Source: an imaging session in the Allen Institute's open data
# Visual cortex fills a pause with partly different neurons when the mouse runs and when it rests

This mouse never settled. In 73 minutes it broke into a run 418 times, typically sprinting at 50 cm/s for five seconds and then stopping dead. On the screen, one striped pattern flashed at a steady beat and now and then failed to arrive. The same small silence was therefore presented to two different states of the same cortex, many times over.

In the resting mouse, the silence was the bigger event. The average neuron was more than twice as active after a second of blank screen as during the pattern. About a quarter of the neurons climbed through the pauses until the next flash shut them off. Neurons also climbed when the mouse ran, but the strongest of them were mostly different cells. What looks from a distance like one signal for a missing stimulus is carried by a population whose membership shifts as the mouse starts and stops.

## The circuit and the experiment

Primary visual cortex (V1) receives the eye's signals through the thalamus, mainly in layer 4, and passes them to layers 2/3 and 5 and to neighbouring areas such as the lateromedial area (LM). A large visual pattern excites the neurons tuned to it and recruits inhibition onto many others. Predictive theories add that cortex learns what should come next and signals when it does not.

The Allen Institute's OpenScope project imaged V1 and LM together in a 14-week-old male mouse, head-fixed on a disc, with no task. The calcium indicator jGCaMP8s was confined to cell bodies and expressed in excitatory and inhibitory neurons alike. There were 1,688 neurons, at four depths per area between 65 and 398 µm, which I treat as layers 1, 2/3, 4 and upper 5. Activity is given as the percentage change in fluorescence (ΔF/F). The cells were ordinary visual neurons: at least 57% were tuned to grating direction, and their responses began within about 0.1 s of the stimulus.

In the main block, one full-screen drifting grating appeared 2,239 times in 27 minutes, for 0.37 s each time, with grey gaps of 0.33 s. A few gaps were changed to 0.13 or 0.48 s. On 68 occasions a delayed or omitted grating left the screen grey for about a second, which I call a pause. Blocks before and after kept the beat but mixed 14 directions. A later block kept the single grating but made the gaps irregular and longer, 0.83 s on average. The session ended with other stimuli, including a movie and small patches flashed on grey.

## 1. At rest, the grating mainly turns neurons down

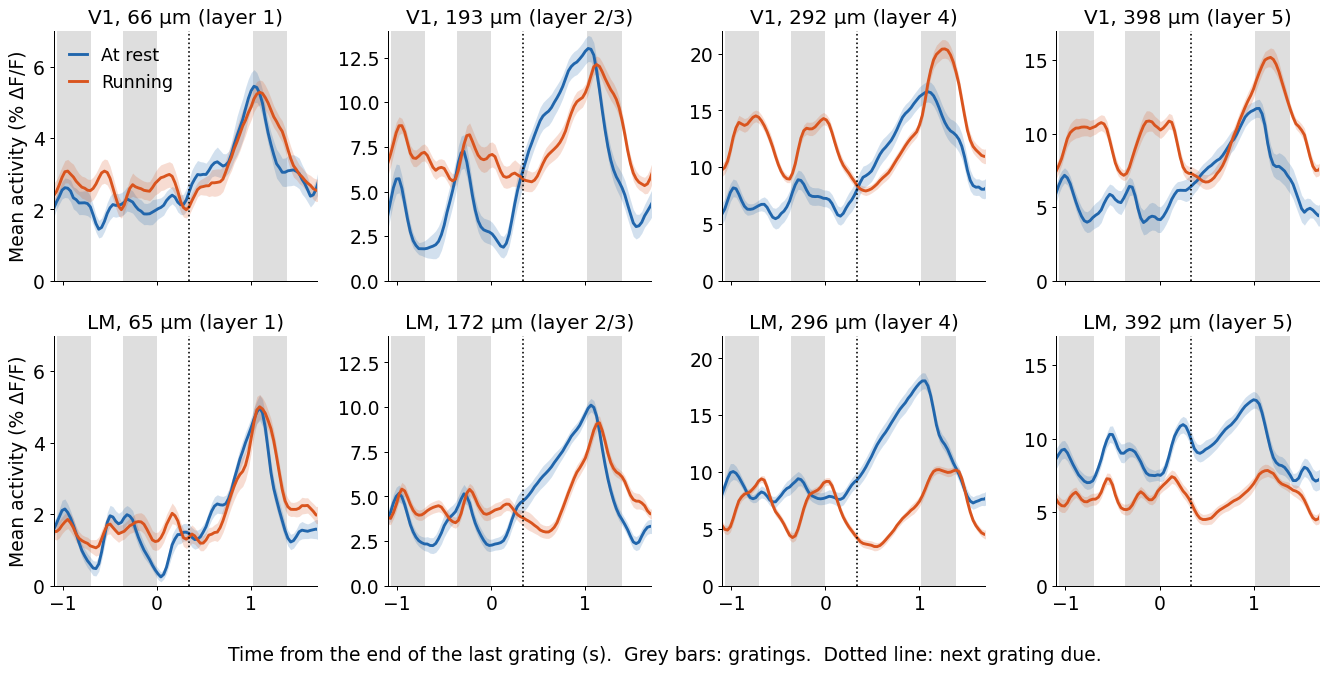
Each panel shows the average of all neurons at one depth through two ordinary gratings and a pause. In the resting mouse, layer 2/3 ran in opposite phase to the stimulus: it rose in each gap and fell during each grating. Its estimated firing during the grating was only about 26% of that in the gap in V1, and 39% in LM.

Across all depths at rest, the grating lowered activity in 35% of neurons and raised it in 14%, counting reliable changes of at least 2% ΔF/F from the end of the gap. Running reversed the balance, to 18% lowered and 33% raised. Individual neurons changed sign almost entirely in one direction: 109 went from suppressed at rest to excited during running, and only 5 did the opposite. Layer 4 followed the stimulus most strongly during running, firing about twice as much in the grating as in the gap. Layer 2/3 merely broke even.

One candidate mechanism is surround suppression, although grating size was not varied here. Most mouse V1 neurons respond less to large stimuli than to small ones, and locomotion weakens that suppression (Ayaz and colleagues, 2013). Somatostatin-expressing interneurons are thought to supply part of it. In resting layer 2/3, inhibition seems to win outright, so that each flash interrupts activity that would otherwise be building.

## 2. A quarter of the neurons climb when the grating stays away

When the interruption did not come, activity kept building. At rest, the whole population averaged 11.6% ΔF/F late in the pause, against 4.9% during a grating. During running the two were equal, at 7.8%.

In 408 neurons (24%), activity late in the pause exceeded that at any phase of the normal cycle. Ordinary cycles put to the same test yielded at most three cells. These pause cells were spread evenly, making up 26% of V1 and 22% of LM, and 22 to 29% of each layer. They included 30 of the 126 cells in layer 1, where nearly all neurons are inhibitory. The median pause cell rose by 13% ΔF/F and the top tenth by more than 40%. The rise was seven times larger in the cell bodies than in the surrounding tissue. It was dependable enough that the group's activity marked every one of the 68 pauses.

The cells did not wait for the missing grating and then start together. The 289 strongest began at their own repeatable times, mostly between 0.23 and 0.63 s after the last grating ended. More than a third were under way before the absence could have reached the cortex. The returning grating cut their signal by half within 0.2 s.

The pause activity was no picture of the missing stimulus. With each neuron scaled to its own variability, the pause pattern was unrelated to the pattern evoked by the grating (correlations of 0.01 running and 0.02 at rest). It bore a weak resemblance to activity on the nearly blank screen at the end of the session (0.37 and 0.16). But pause cells fired roughly two to five times more in a pause than on that screen, so they may overshoot their idle level. They were not specialists in absence, either, since half were tuned to grating direction.

Ramps through omitted images are known in VIP interneurons, which inhibit other inhibitory cells (Garrett and colleagues, 2020). Electrical recordings also show visual cortical firing that ramps straight through an omission (Nitzan and Buzsáki, 2025). VIP cells are far too rare to make up a quarter of all neurons, so many pause cells here are presumably excitatory. The simplest explanation is a rebound, in which each cell escapes at its own pace from the inhibition left by the last grating.

## 3. Running exchanges the active population

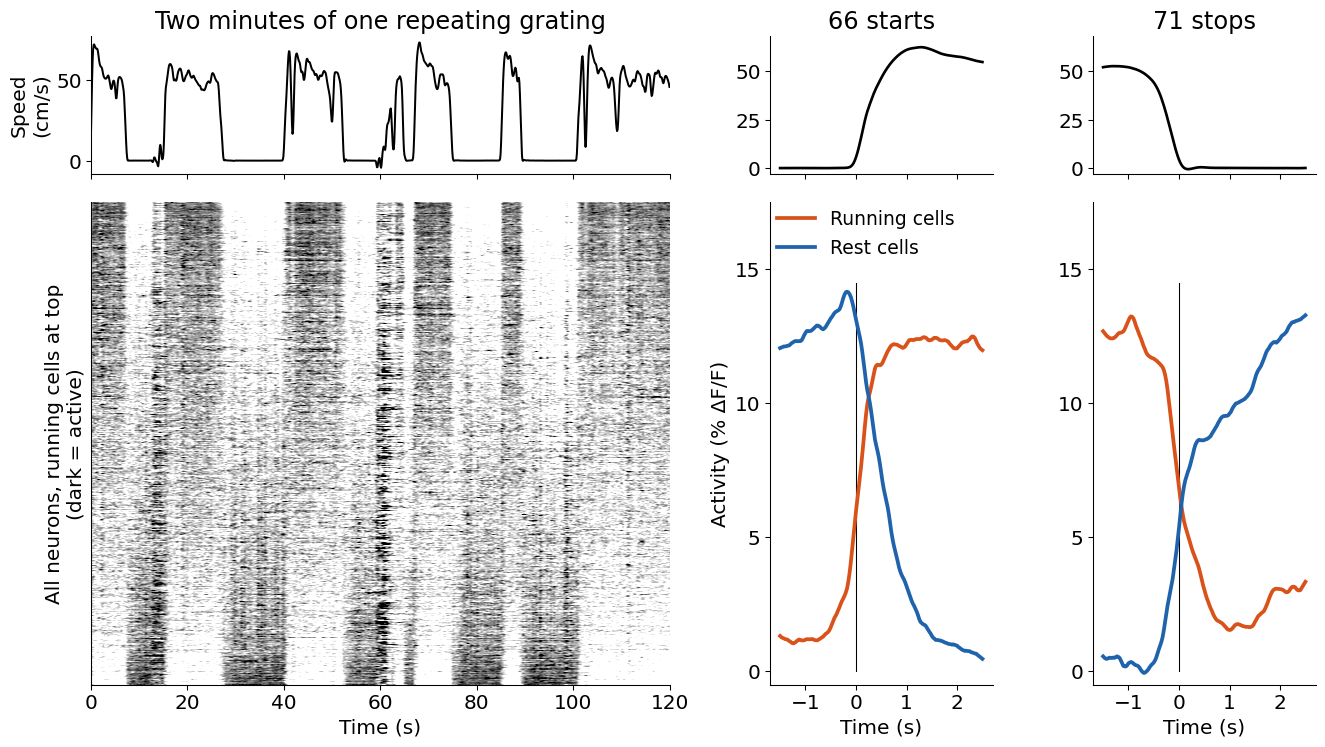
Running did more than turn up the gain. In the main block, 832 neurons (49%) were reliably more active during running and 537 (32%) were more active at rest, where chance would give under 1%. The two groups nearly traded places. Running cells went from 1.6% to 12.6% ΔF/F when the mouse ran, while rest cells went from 12.7% to 0.9%. Preferences held from the first half of the block to the second (correlation 0.87), and the two kinds of cell were intermingled.

The areas struck different balances. Running raised mean activity in V1 from 5.1% to 9.2%. In LM the gains and losses roughly cancelled, giving 6.1% at rest and 5.3% during running. An average over LM would have suggested that running hardly mattered, although it changed more than three quarters of the cells there.

Running cells moved first. At a start, they were halfway up about 0.15 s before the wheel reached half speed. Rest cells were halfway down about 0.4 s after it, but that lag is mostly the slow decay of calcium. Their estimated firing fell in step with the wheel and largely returned as it stopped.

Movement of the brain can brighten some cells and dim others, and may inflate these counts. However, sharp calcium transients were also more frequent in the preferred state in 65% of running cells and 84% of rest cells. Nor would movement readily produce an effect that depends on the picture. During the movie, 86% of running cells still preferred running, but only 52% of rest cells still preferred rest, and LM as a whole was then more active during running. Being a rest cell depends on what is on the screen.

Other work shows that cholinergic axons bring visual cortex an on-or-off signal of locomotion (Yogesh and Keller, 2024). Running also recruits somatostatin interneurons during visual stimulation, but hardly at all in darkness (Pakan and colleagues, 2016). My guess is that a fast signal of the first kind lifts the running cells, and that inhibition needing both running and the grating then silences the rest cells.

## 4. The two states fill the same pause with partly different cells

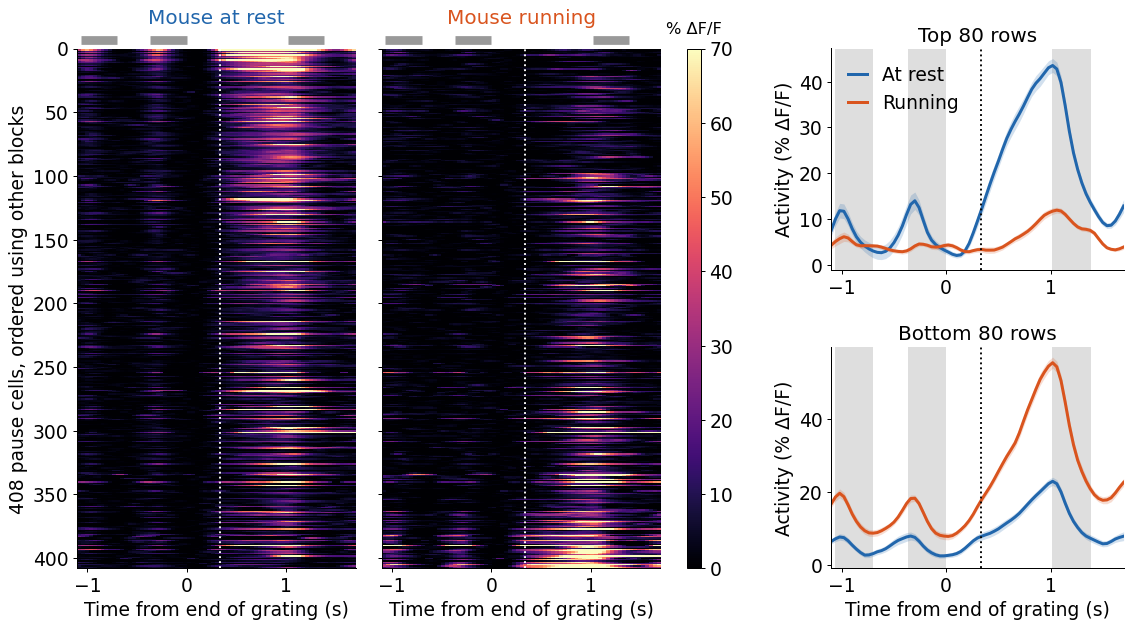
The two maps show the same pause cells in the same order, during 24 pauses at rest and 23 during running. The order comes from the cells' behaviour in other blocks. The 80 cells at the top rose by 35% ΔF/F at rest and by only 5% during running. The 80 at the bottom rose by 15% at rest and 37% during running. Preference is graded, and about 40% of pause cells rose reliably in both states.

The turnover was far greater than trial-to-trial noise. Of the 100 neurons that rose most in one set of pauses, 69 (at rest) to 78 (running) were also in the top 100 in another set from the same state. Only 35 were shared across states, where chance would give 6. Of the 408 pause cells, 149 reliably rose more at rest and 49 rose more during running. More than nine in ten of these kept their preference in the irregular block, which came over ten minutes later.

Timing differed too. The ramp passed 5% ΔF/F at 0.29 s after the grating at rest, and at 0.44 s during running. V1 ended the pause at a similar average level in either state, whereas layers 4 and 5 of LM reached only about half their resting level during running.

A change in running did not cause the ramps, since they appeared with the wheel motionless and with it turning throughout. Nor did the mouse detectably brake for a pause (27 pauses that began during running, p = 0.42), although slowing after omissions has been seen in larger data sets (Nitzan and Buzsáki, 2025).

Probably the pause lifts a common restraint, and behavioural state decides which neurons are close enough to threshold to take advantage. In partial support, a cell's preferred state for pauses went with its preferred state on the nearly blank screen (correlation 0.36).

## 5. The same second of grey evokes more after a monotonous past

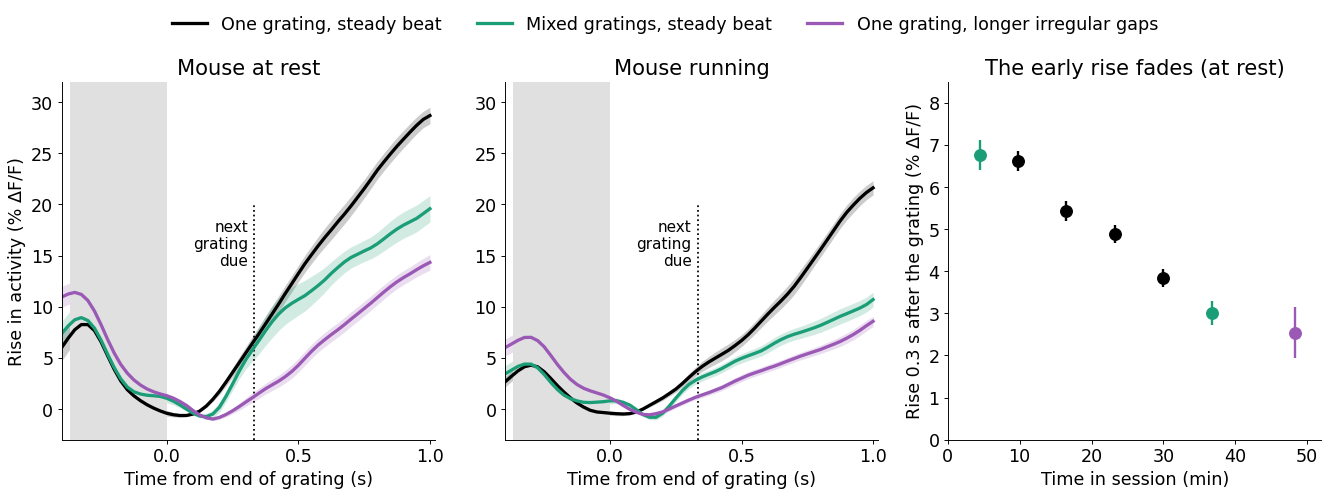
A fixed rebound would follow every grating in the same way, and this one did not. The curves follow the 400 neurons that rose most across all three kinds of block, measured on pauses that were not used to choose them. At rest, a second of grey raised their activity by 29% ΔF/F after one grating at a steady beat. The rise was 20% after mixed gratings at that beat, and 14% after one grating with irregular gaps. During running the values were 22%, 11% and 9%. The main block's advantage held within each state (p < 0.0001) and in the average of all neurons. Slow drift is an unlikely cause, because the mixed blocks gave smaller ramps both before and after the main block.

The start of the ramp did drift, as the right-hand panel shows. Under an unchanged beat, the resting rise at 0.3 s faded from 6.8% in the first mixed block to 3.0% in the second. It was also smaller when the last grating had followed a long gap. Together these account for the slow start in the later, irregular block, where the rise was 2.5% after gaps of near-normal length. There is thus no sign that the cells anticipated the beat.

Repeating the same grating mattered late. The single-grating and mixed-grating curves rose together until about 0.45 s and parted only after the grating was overdue. That is the best evidence here for a response to a broken expectation, although no mixed-block pause followed the repeated direction itself. The effect needed no lengthy learning. The first pause, only 32 gratings into the main block, produced a ramp of full size for a running mouse (21%). The ramps did not grow over the next 27 minutes. A preprint likewise reports grey-screen ramps in V1 that were present before training (Knudstrup and colleagues, 2024).

Adaptation offers a rival account. Frequent, identical gratings may tire one particular set of inhibitory pathways, allowing a larger rebound. The main block had both the most predictable stimulus and the most repeated one, so this session cannot separate expectation from adaptation.

## 6. A late grating gains nothing from being unexpected

The 229 neurons most clearly driven by the repeated grating ignored small changes in its timing. With running and leftover calcium allowed for, their response changed by +3% after a gap of 0.13 s and by −1% after 0.48 s, both within error. After a full second it was 11% larger. It was also 8% larger after that gap in the irregular block, where a long wait was no surprise. A different estimate of firing makes both increases about one third, and again leaves them equal.

The average hides some reshuffling: after a pause, 54 of these cells responded reliably more and 36 reliably less. The identity of the previous stimulus counted most when there was no gap at all. In a block of back-to-back gratings, a repeat of the same direction lowered tuned responses by at least 18%.

Ordinary recovery from adaptation could explain the larger response after a long wait, with no need for a signal of surprise.

## 7. Two thousand repeats cost little, and resting responses grow

Repetition weakened the response only modestly. In 145 neurons that preferred the repeated direction, estimated firing on running trials stayed within 10% of its earlier level for the first 30 s of the main block. Over the next 90 s it was 8 to 26% lower, depending on the estimate. At the end of the block it was 11 to 19% below that in the mixed block that followed.

Beneath this discount, responses grew, chiefly at rest. From the first quarter of the main block to the last, the 229 driven cells went from 7.0% to 11.7% ΔF/F at rest, and 82% of them increased. During running they went from 18.2% to 21.2%, at nearly the same speed. Part of this came from lower activity between gratings, and estimated firing grew by about 30% at rest and under 10% during running. The growth was also present in the uncorrected brightness changes, and the focus drifted by no more than 7.5 µm.

This was not learning about that particular grating. During running, responses to all 14 directions were larger afterwards, and the repeated direction gained no special advantage. A slow rise in arousal or a general easing of inhibition could explain it, with rest coming to resemble running. I had no pupil measurement to test this.

## What the session suggests

The measurements come from one mouse on one day, with cell types unidentified and the mouse's earlier exposure to these gratings unknown. They show a cortex in which a rhythmic stimulus repeatedly cuts off a rising tide of activity. Recent history affects how high that activity climbs, and locomotion strongly shapes which neurons carry it.

My interpretation is that this arrangement can report an overdue event without any dedicated error neurons. Cells that are reset by every stimulus, and that climb until the next one, reach unusual levels only when the wait is unusually long. Whether the late extra rise after a monotonous sequence adds a true prediction remains open. Holding the number of repeats constant while changing only their predictability would test it.

